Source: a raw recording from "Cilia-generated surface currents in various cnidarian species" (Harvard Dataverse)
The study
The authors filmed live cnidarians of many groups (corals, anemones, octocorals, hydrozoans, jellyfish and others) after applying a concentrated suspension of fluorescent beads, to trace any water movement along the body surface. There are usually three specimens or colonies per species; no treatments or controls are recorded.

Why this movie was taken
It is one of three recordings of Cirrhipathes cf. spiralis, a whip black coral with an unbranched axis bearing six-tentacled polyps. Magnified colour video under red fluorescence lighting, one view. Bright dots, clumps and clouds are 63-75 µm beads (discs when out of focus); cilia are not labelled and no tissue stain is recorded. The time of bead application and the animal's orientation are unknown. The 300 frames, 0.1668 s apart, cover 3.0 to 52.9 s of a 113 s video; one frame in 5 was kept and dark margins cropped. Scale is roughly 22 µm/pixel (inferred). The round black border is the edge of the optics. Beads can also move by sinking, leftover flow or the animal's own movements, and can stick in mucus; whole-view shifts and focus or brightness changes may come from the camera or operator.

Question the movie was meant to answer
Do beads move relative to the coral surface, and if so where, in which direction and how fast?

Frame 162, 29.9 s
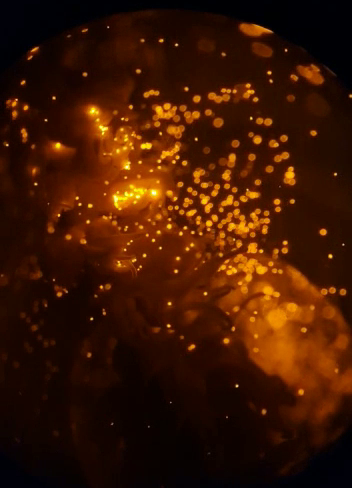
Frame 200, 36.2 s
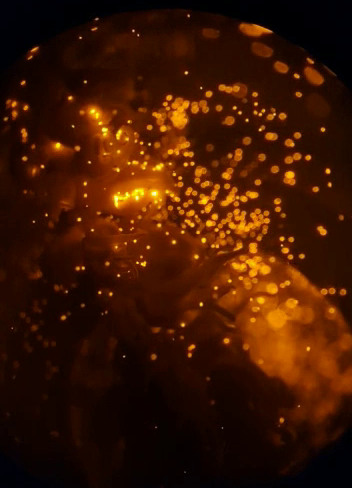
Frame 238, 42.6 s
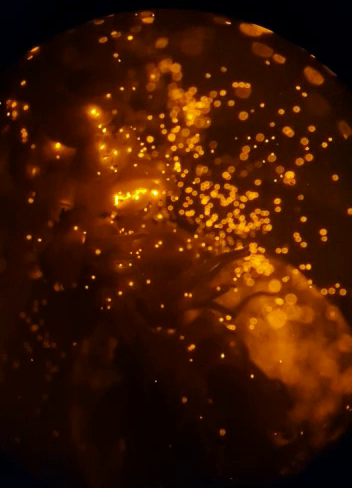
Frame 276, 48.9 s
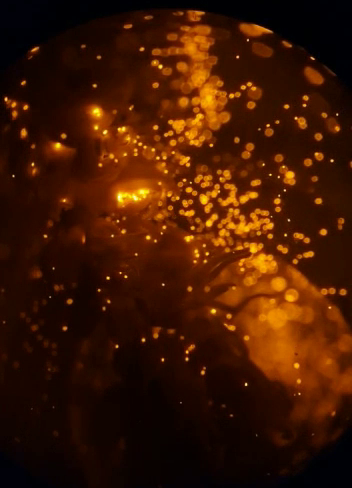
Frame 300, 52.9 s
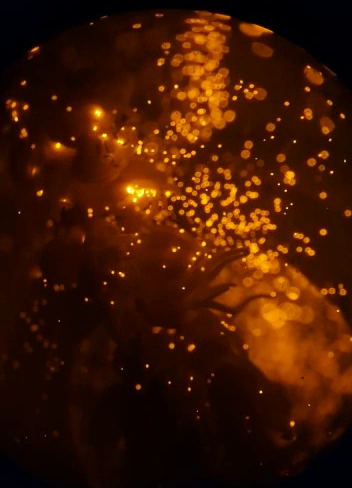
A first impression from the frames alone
Single inert beads repeatedly vanish at one point of a ring, as if swallowed one by one. Seen: beads climb the lobe, circle the ring, tighten toward the slit and fade at nearly the same spot at about 35.5, 37.9, 43.9 and 50.9 s, while the ring stays recognisable. A row of three is lost in succession. Established: black corals feed through a mouth on an oral cone, and ciliary flow toward the mouth is reported for other black corals. Inference: the polyp takes in inert, food-free beads by surface transport along a curved path, with no tentacle seen delivering them. If confirmed, this would be non-selective ciliary particle feeding on a scale of tens of seconds. A covering fold or depth change is the main alternative.

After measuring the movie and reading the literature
Beads circle a coral ring, then fade
On one black coral polyp, plastic beads travel round a small slit-bearing ring in one direction at about ten seconds per turn and several fade from sight near the slit, but whether they are swallowed or slip behind tissue cannot be told from this film.

Swallowing could not be tested: there is no gut count, side view, focal series or ciliary arrest, and only half of the video is available. What follows is one ring in one movie.

Beads climb a lobe and circle a small slit-bearing ring. Of 15 tracks that stay near it, 11 turn counter-clockwise by more than 90 degrees, one turns clockwise and three barely turn; in the window of interest it is 6 of 6. Four make a full turn or more, against at most one at any of 320 control centres in the same movie. A turn takes 9-12 s. The circling is therefore real; that cilia drive it is an inference.

Several beads then fade. Three of the four quoted losses share one point to within about 1 px; the fourth happens earlier, at 34.0-34.7 s, about 5 px away. The beads slow and narrow rather than broaden, so they are being covered or entering something. A blob loses its light in steps, consistent with at least two successive losses. Not every bead is lost: one passes the spot and another leaves. Repeated vanishing at one place also occurs elsewhere in the view.

Passage behind tissue remains open. On the same lobe, beads fade at one place and brighten 7.5 px away within a few frames, then go on to the ring. At the ring itself, two losses coincide with beads appearing at the rim, but such appearances are frequent enough for chance (2 of 4 within 3 frames, chance 0.45 each). I give entry of some beads about 50%, passage behind tissue about 40%.

Could the data have produced it? A single two-dimensional view of a tilted lobe can turn passage round an edge into a disappearance; this is the main weakness. Keeping one frame in five (0.167 s) cannot fake the rotation direction, since beads move a fraction of a pixel to about a pixel per frame here. There is no averaging. The excerpt ends at 52.9 s, so later reappearance is not excluded.

Neither of two replicate movies shows such a ring, and in colony #2 beads beside a slit stay visible.

The source paper reports currents toward mouth parts in this species and washed the beads in unfiltered seawater, so 'food-free' is unsupported. PMC13319206 already reports ciliary transport to black coral mouths, vortices at the open mouth, microalgae ingestion and ejection. What is left as possibly new is the circular path of large beads around the lip.

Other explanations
1) Passage behind or under translucent tissue, with or without later emergence: about 40%. For: on the same lobe beads fade at (103.5,153) and brighten at (111,154), 7.5 px away, within a few frames at f160-164 and f230-234, similarly f247-252. At the ring, rim beads brighten as others fade at f188-192 and f208-216. Against: a base-rate test shows that these matches are no better than chance: within 3 frames 2 of 4 losses match a rim onset, chance 0.45 each; within 5 frames 3 of 4, chance 0.61 each. Four events cannot exclude it either.
2) Focus or depth change: about 5%. Fading beads do not broaden and neighbours stay sharp; a steep dive into shade is not excluded.
3) Drift, brightness or tracking artefact: under 5% for the main fades; it does explain the mistimed first event.
4) Entry followed by ejection, as reported in another black coral: not separable from entry or rival 1.
5) For the circling: leftover flow. Unlikely, as the one-sense winding is confined to the ring against 320 control centres, but the cause is untested.

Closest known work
Nearest: PMC13319206 (opened; passages), black corals Stichopathes sp. and Antipathella wollastoni. Same: ciliary flow carries particles to mouth openings; 0.25 mm vortices at the open mouth of Stichopathes; one rotation ~6 s; microalgae ingestion observed in Stichopathes; particles occasionally ejected. Differs: other genera, other particles, and no circumferential path of single large beads around the lip in what I read. Left as possibly new: only that path, in one polyp.
PMC13111671 (opened): source; same species and beads, currents to mouth parts; the ring and losses not described in passages read.
PMC6890796, PMC8795188 (not opened; search summaries): stony corals and microplastics. PMC7200650 (not opened): ciliary vortices in Porites.

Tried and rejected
Camera drift, brightness change, duplicate frames: too small to explain it. Defocus: widths do not grow. Rim reappearance matched to losses: no better than chance, so my earlier weight on it was reduced. Freely chosen winding centres: too many false hits, replaced by a fixed centre against 320 controls. Low-threshold gain/loss list: too noisy for a test. Rotation in other colonies: not found.

